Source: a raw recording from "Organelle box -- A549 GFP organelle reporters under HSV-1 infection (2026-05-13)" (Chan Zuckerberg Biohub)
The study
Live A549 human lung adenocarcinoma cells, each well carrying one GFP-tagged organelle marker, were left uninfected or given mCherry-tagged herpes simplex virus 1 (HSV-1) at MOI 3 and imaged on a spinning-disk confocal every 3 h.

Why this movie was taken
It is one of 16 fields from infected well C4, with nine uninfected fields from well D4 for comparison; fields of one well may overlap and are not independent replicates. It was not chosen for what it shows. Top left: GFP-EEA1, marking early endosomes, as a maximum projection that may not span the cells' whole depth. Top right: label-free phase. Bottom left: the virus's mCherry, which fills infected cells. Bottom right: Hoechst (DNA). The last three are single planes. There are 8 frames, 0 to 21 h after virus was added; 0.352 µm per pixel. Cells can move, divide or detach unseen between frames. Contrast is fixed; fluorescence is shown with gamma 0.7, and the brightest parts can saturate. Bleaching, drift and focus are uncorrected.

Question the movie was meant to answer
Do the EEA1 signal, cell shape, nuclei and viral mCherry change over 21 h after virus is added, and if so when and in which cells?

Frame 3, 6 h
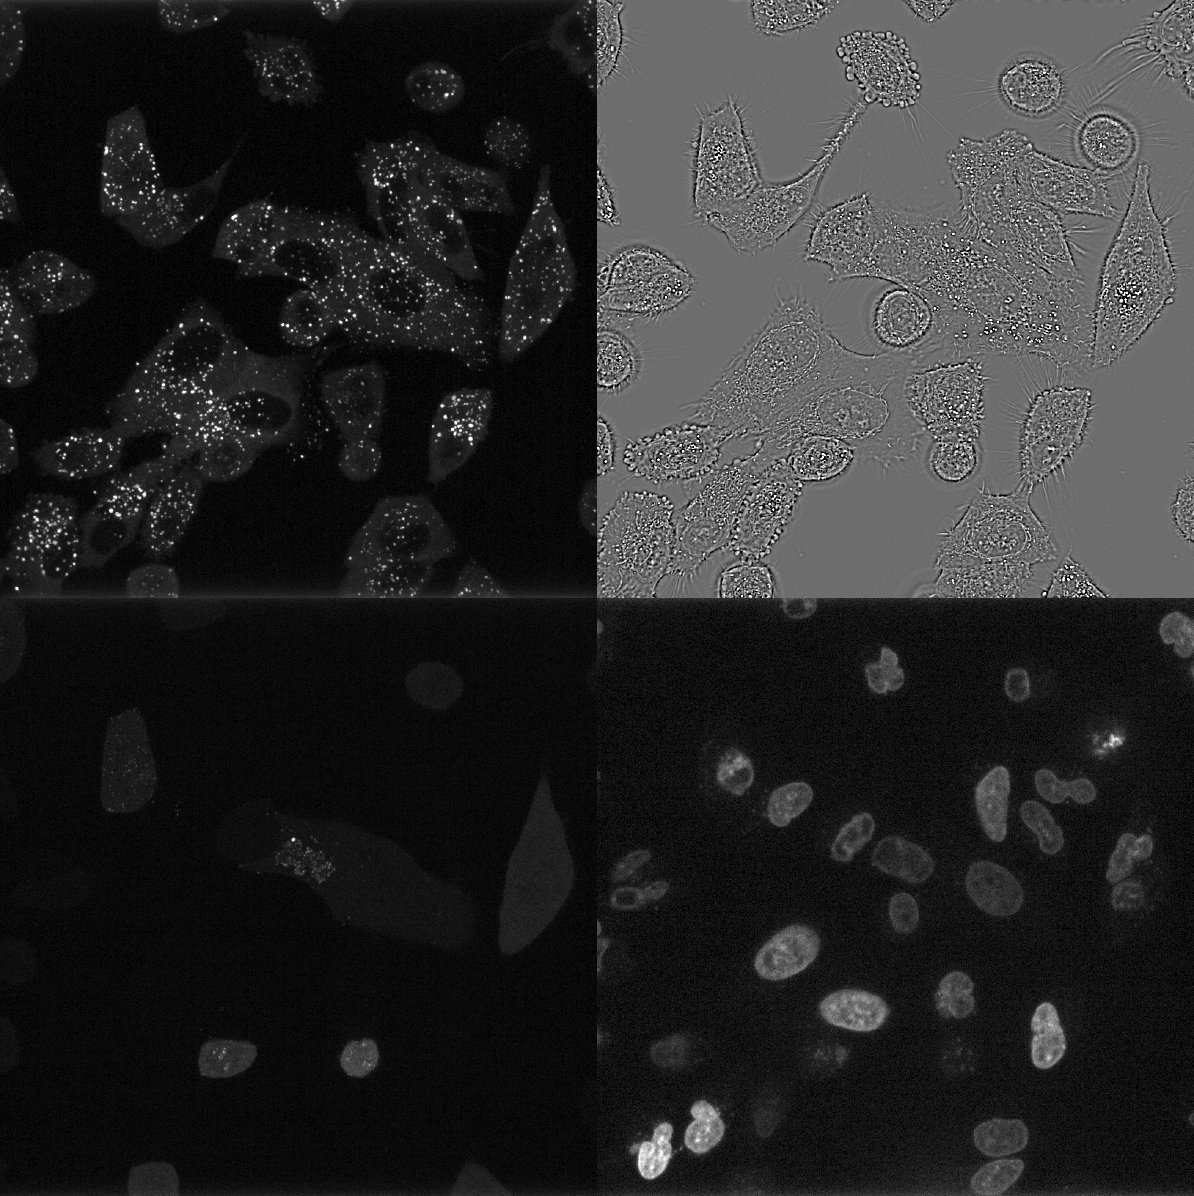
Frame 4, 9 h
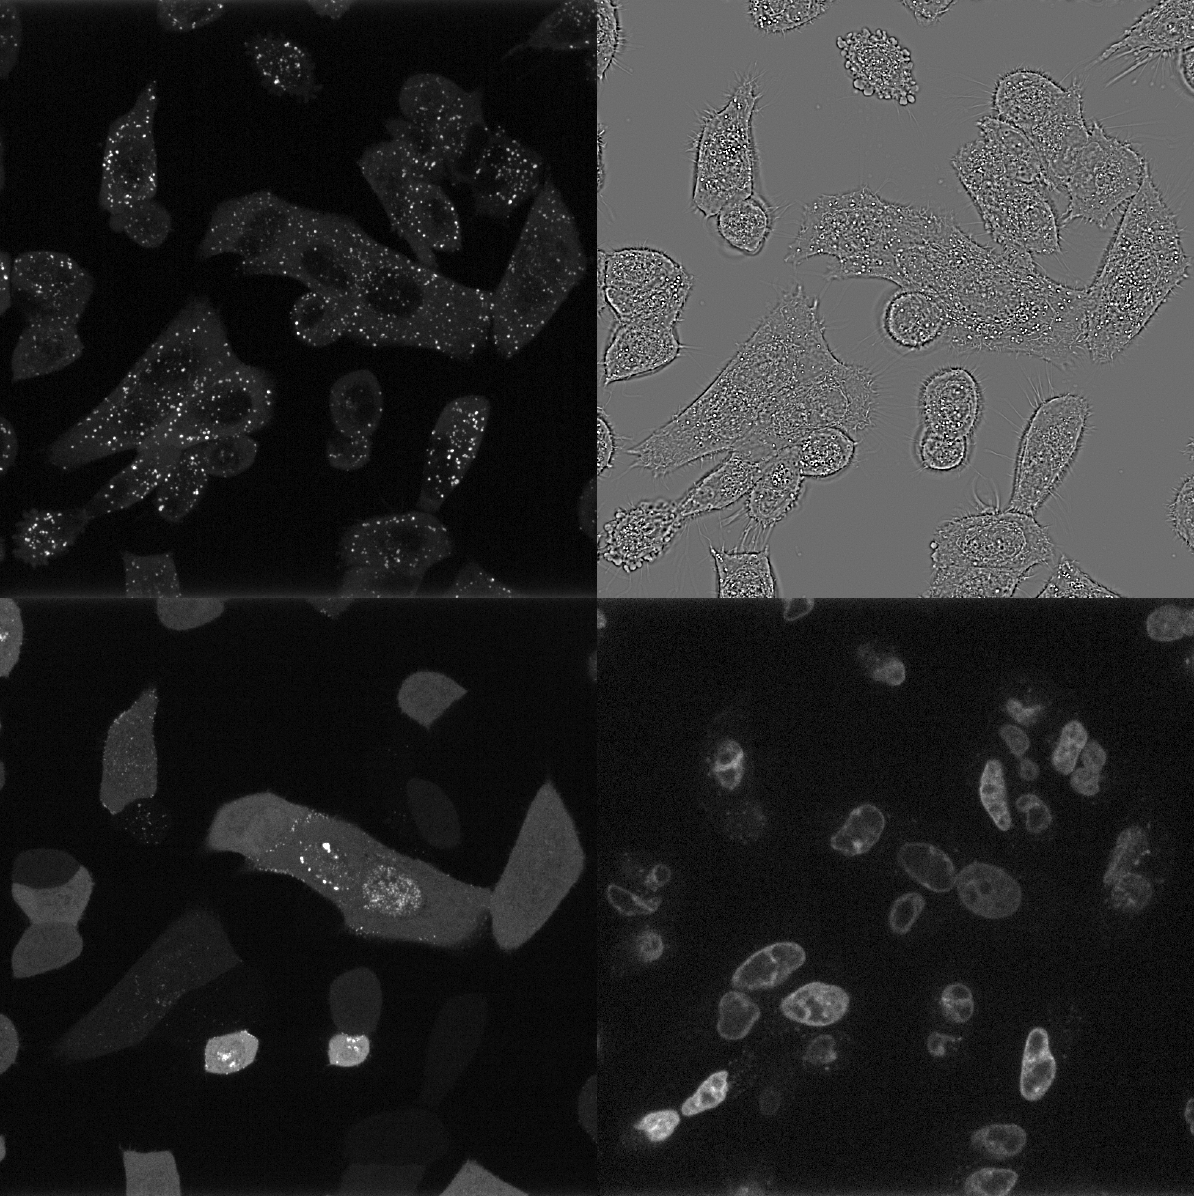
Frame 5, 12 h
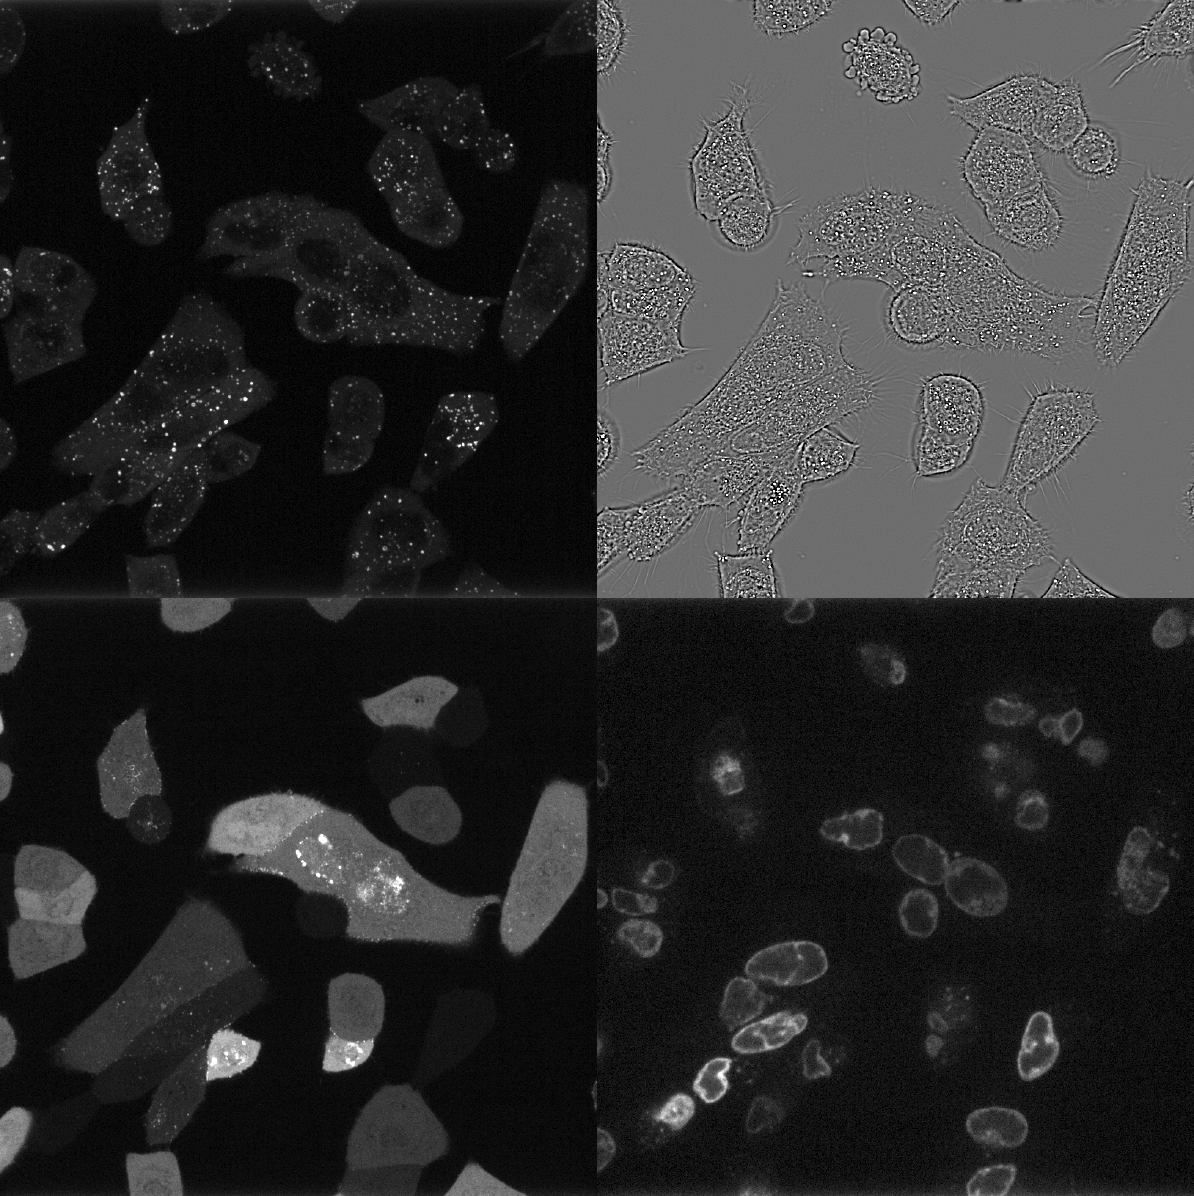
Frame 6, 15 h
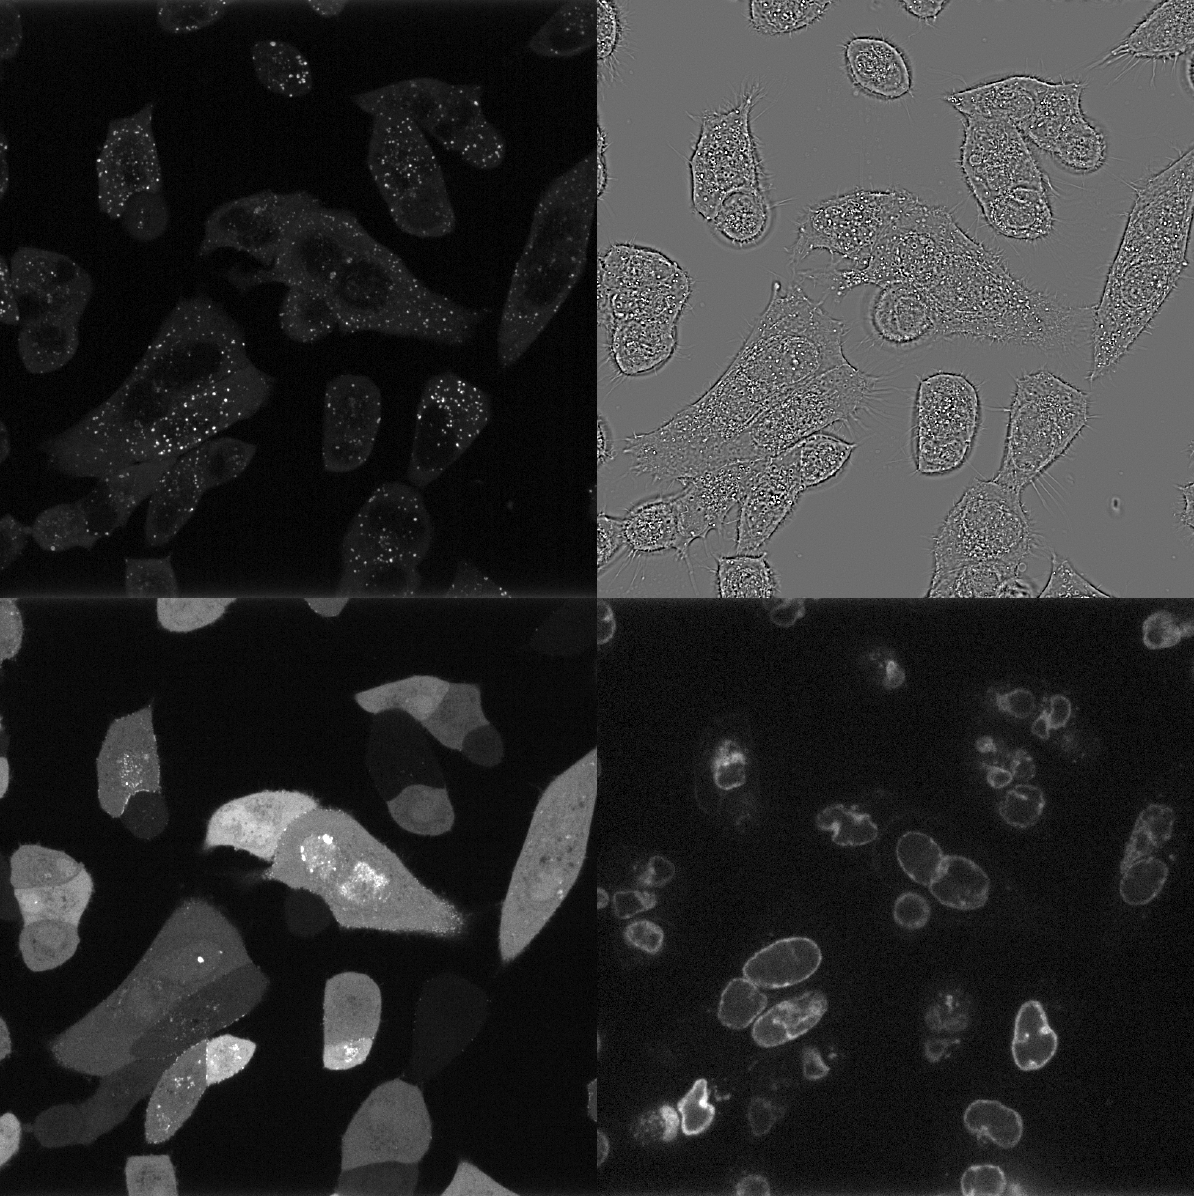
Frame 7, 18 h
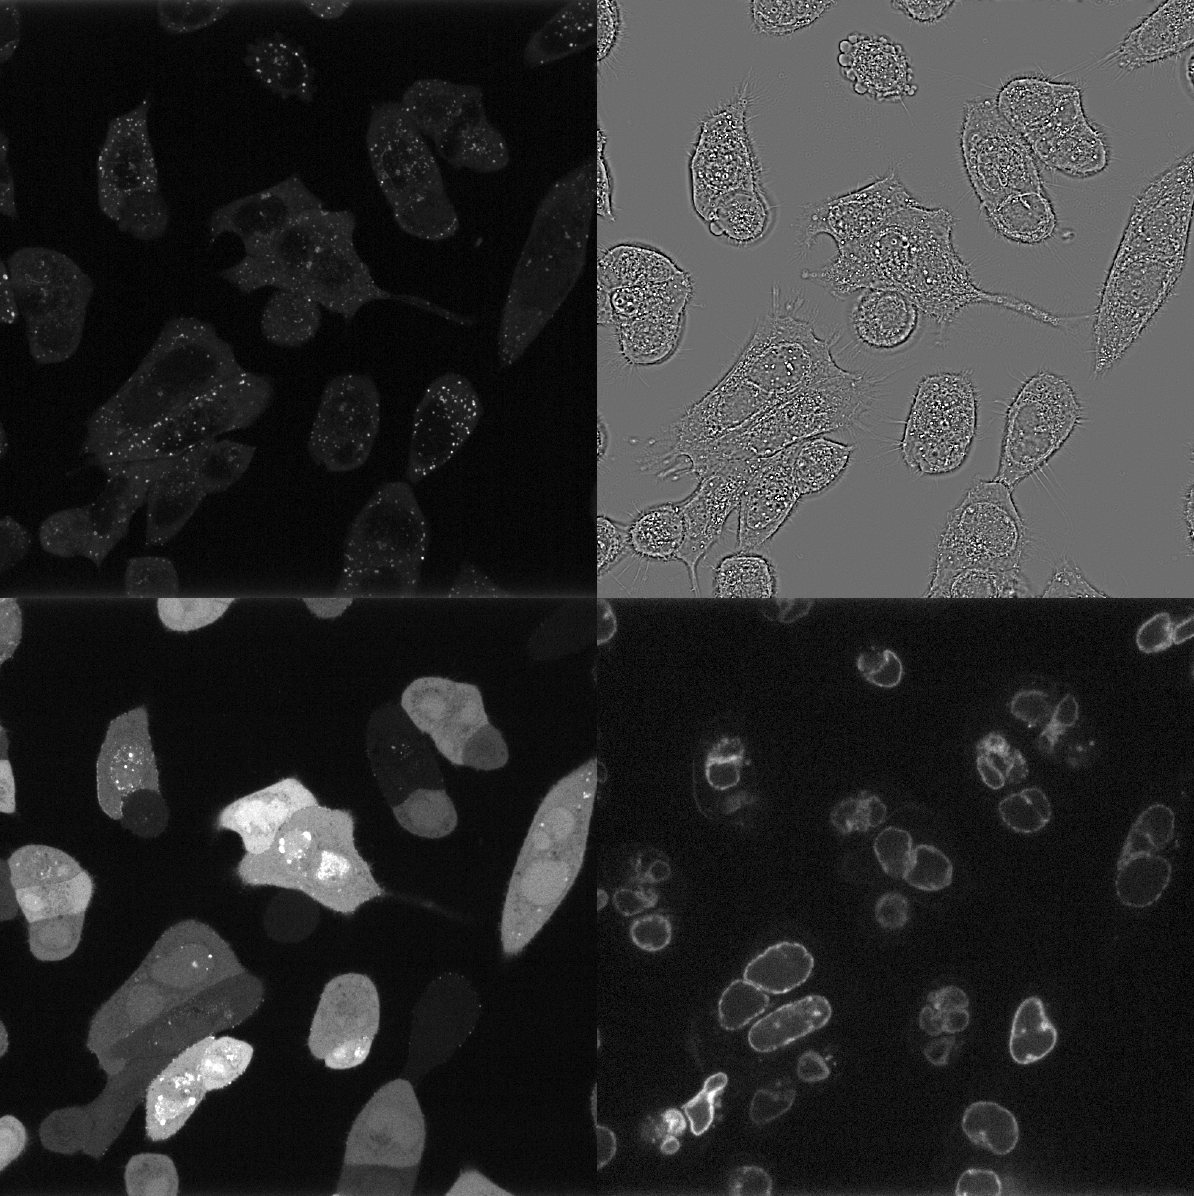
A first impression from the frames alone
Two nuclei in apparently one cytoplasm mature out of step and end in different architectures. Seen: at 6 h mCherry granules lie over only one nucleus. At 9 h that nucleus has a few dominant foci while the second is just finely granular. By 15 h the second has merged into one irregular mass, while the first keeps several separate foci to 21 h, so the later nucleus overtakes the earlier one in coalescence. No diffuse mCherry step is seen between the two nuclei, although steps are sharp between other neighbours. Inference: if the cell is binucleate, both nuclei draw on the same pool of viral protein, so timing and final form would be set inside each nucleus, for example by genome number, genome arrival time or chromatin state. This makes a natural shared-cytoplasm control. Two overlapping cells of equal brightness remain possible.

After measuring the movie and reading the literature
Two nuclei, one cell, infection out of step
In one herpes-infected cell that appears to hold two nuclei in one well-mixed cytoplasm, one nucleus was full of red viral granules at 6 h when the other had none, and their patterns still differed at 18 h; fusion of two cells at different stages is the likeliest but unproven reason.

Herpes simplex virus copies its DNA and builds capsids in the nucleus, from proteins made in the cytoplasm. Two nuclei fed by one cytoplasm could show how far each nucleus sets its own pace. The tests that would prove a shared cytoplasm (membrane dye, photobleaching, mCherry z-stack) cannot be run on this archive.

What is seen, in 1 of 1 cell named: at 6 h the left nucleus has mCherry granules over 25.8% of its area and the right has none. At 9 h the left has 11-14 separate bodies while the right is finely granular. At 18 h the left has 3-6 bodies and the right one, at thresholds of 1.5-1.8x cytoplasm. Because frames are 3 h apart, the lag could be anything up to 6 h. The claim that the second nucleus overtakes the first is weaker: both coalesce, the difference vanishes at low thresholds, reverses at the highest at 21 h, and the left nucleus is partly saturated. Chromatin lags in the right nucleus at 9 h but not from 12 h.

Diffuse mCherry beside the two nuclei agrees within about 11% in 6 of 6 frames, and the same test finds the step to a neighbour. Phase shows no seam. Against this, rings round the nuclei differ by 9-15%, GFP differs by up to 24%, and another pair that looked seamless at 6 h proved to be two cells.

The first reader did not consider history. By eye, the left nucleus traces at 3 h to a territory separate from the right nucleus's cell, although the GFP step test there was inconclusive. My best explanation (55%) is that two cells at different stages fused between 3 and 6 h. The cause is inferred; no fusion was filmed. If so, the lag begins as cell-to-cell variation and does not isolate genome number or chromatin.

Across four candidates measured, one is clear, one moderate without an onset lag, one weak, and in one the mCherry levels were equal by 9 h. All come from one well, so this is not a general rule.

mCherry and Hoechst are single planes, so the projection affects only GFP; plane choice could alter the late forms, but hardly granules absent from one in-focus nucleus at 6 h. Display gamma was undone; no averaging was applied by the archive to mCherry as far as the record says. The tagged protein is not named. Tagged VP26 gives similar grainy nuclei and aggregates in the nearest paper opened, PMC3432071. HSV fusion and compartment coalescence are known; what remains is one live comparison of nuclei in one apparent cytoplasm.

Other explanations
1. Pre-existing binucleate cell whose nuclei differ in genome number, arrival or chromatin (first reader): about 20%. FOR: one cytoplasm from the first mCherry frame; clustered, multinucleate-looking nuclei also occur in the control. AGAINST: A and B trace to separate territories at 3 h.
2. Two overlapping or abutting cells of similar brightness: about 20%. FOR: a pair without an obvious seam at 6 h in C_4_12 later proved separate; rings differ by 9-15%; GFP A/B is 0.76 at 9 h. AGAINST: mCherry stays close through a roughly 28-fold or larger rise, while the neighbour differs and shows a seam.
3. One focal plane makes the difference: about 5% for everything. Part of the final form could be sampling. AGAINST: at 6 h both nuclei are in focus in Hoechst yet only A has granules.
4. Foci are aggregates of a tagged viral protein rather than replication or assembly sites: compatible with all the above, about 50%. FOR: grainy nuclei and aggregates of tagged VP26. AGAINST: the record does not name the tagged protein and calls the signal cell-filling.

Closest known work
NEAREST OPENED: PMC3432071 (passages). HSV-1 with tagged VP26: nuclei scored as single capsids, grainy, or aggregates, with time, tag and cell type. Same: grainy nuclei and large bodies. Differs: the passages read do not compare nuclei within one cytoplasm. Left as new: the live comparison of two nuclei in one apparent HSV-1 cytoplasm, 1 clear cell.
PMC6546242 (passages): few genomes start replication per cell; compartments move and coalesce. Same: coalescence. Differs: within one nucleus.
PMC5962101 (passages): HSV-1 cell fusion; untreated wild type formed few syncytia of three or more nuclei in Vero cells. Differs: nuclei counted, not staged.
PMC4431828 (passages): VZV-fused cells share viral and cell proteins. Differs: another virus; nuclei not timed against each other in passages read.
PMC8537622 (passages): HSV syncytia often have no more than 10 nuclei. Differs: no nuclear asynchrony in passages read.
PMC13408688 (not opened; abstract): asynchronous malaria nuclei in shared cytoplasm; analogy only.

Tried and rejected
- Watershed segmentation failed for A at 9 h and merged A and B at 21 h; hand-placed ellipses used.
- A single 1.3x threshold merges A's foci; a sweep replaced it, and showed that 'overtakes' depends on threshold.
- GFP step test at 3 h inconclusive.
- Upper-left-neighbour boxes at 12 and 18 h (1.01, 0.58) probably missed the cell and were discarded.
- 3-h mCherry in the left territory not separable from scatter.
- C_4_12 candidate at x400-540 proved to be separate cells.
- Late integrated mCherry rejected because of saturation.
- NOT RUN: between-nucleus lag against between-cell lag across fields; systematic census of binucleate cells.

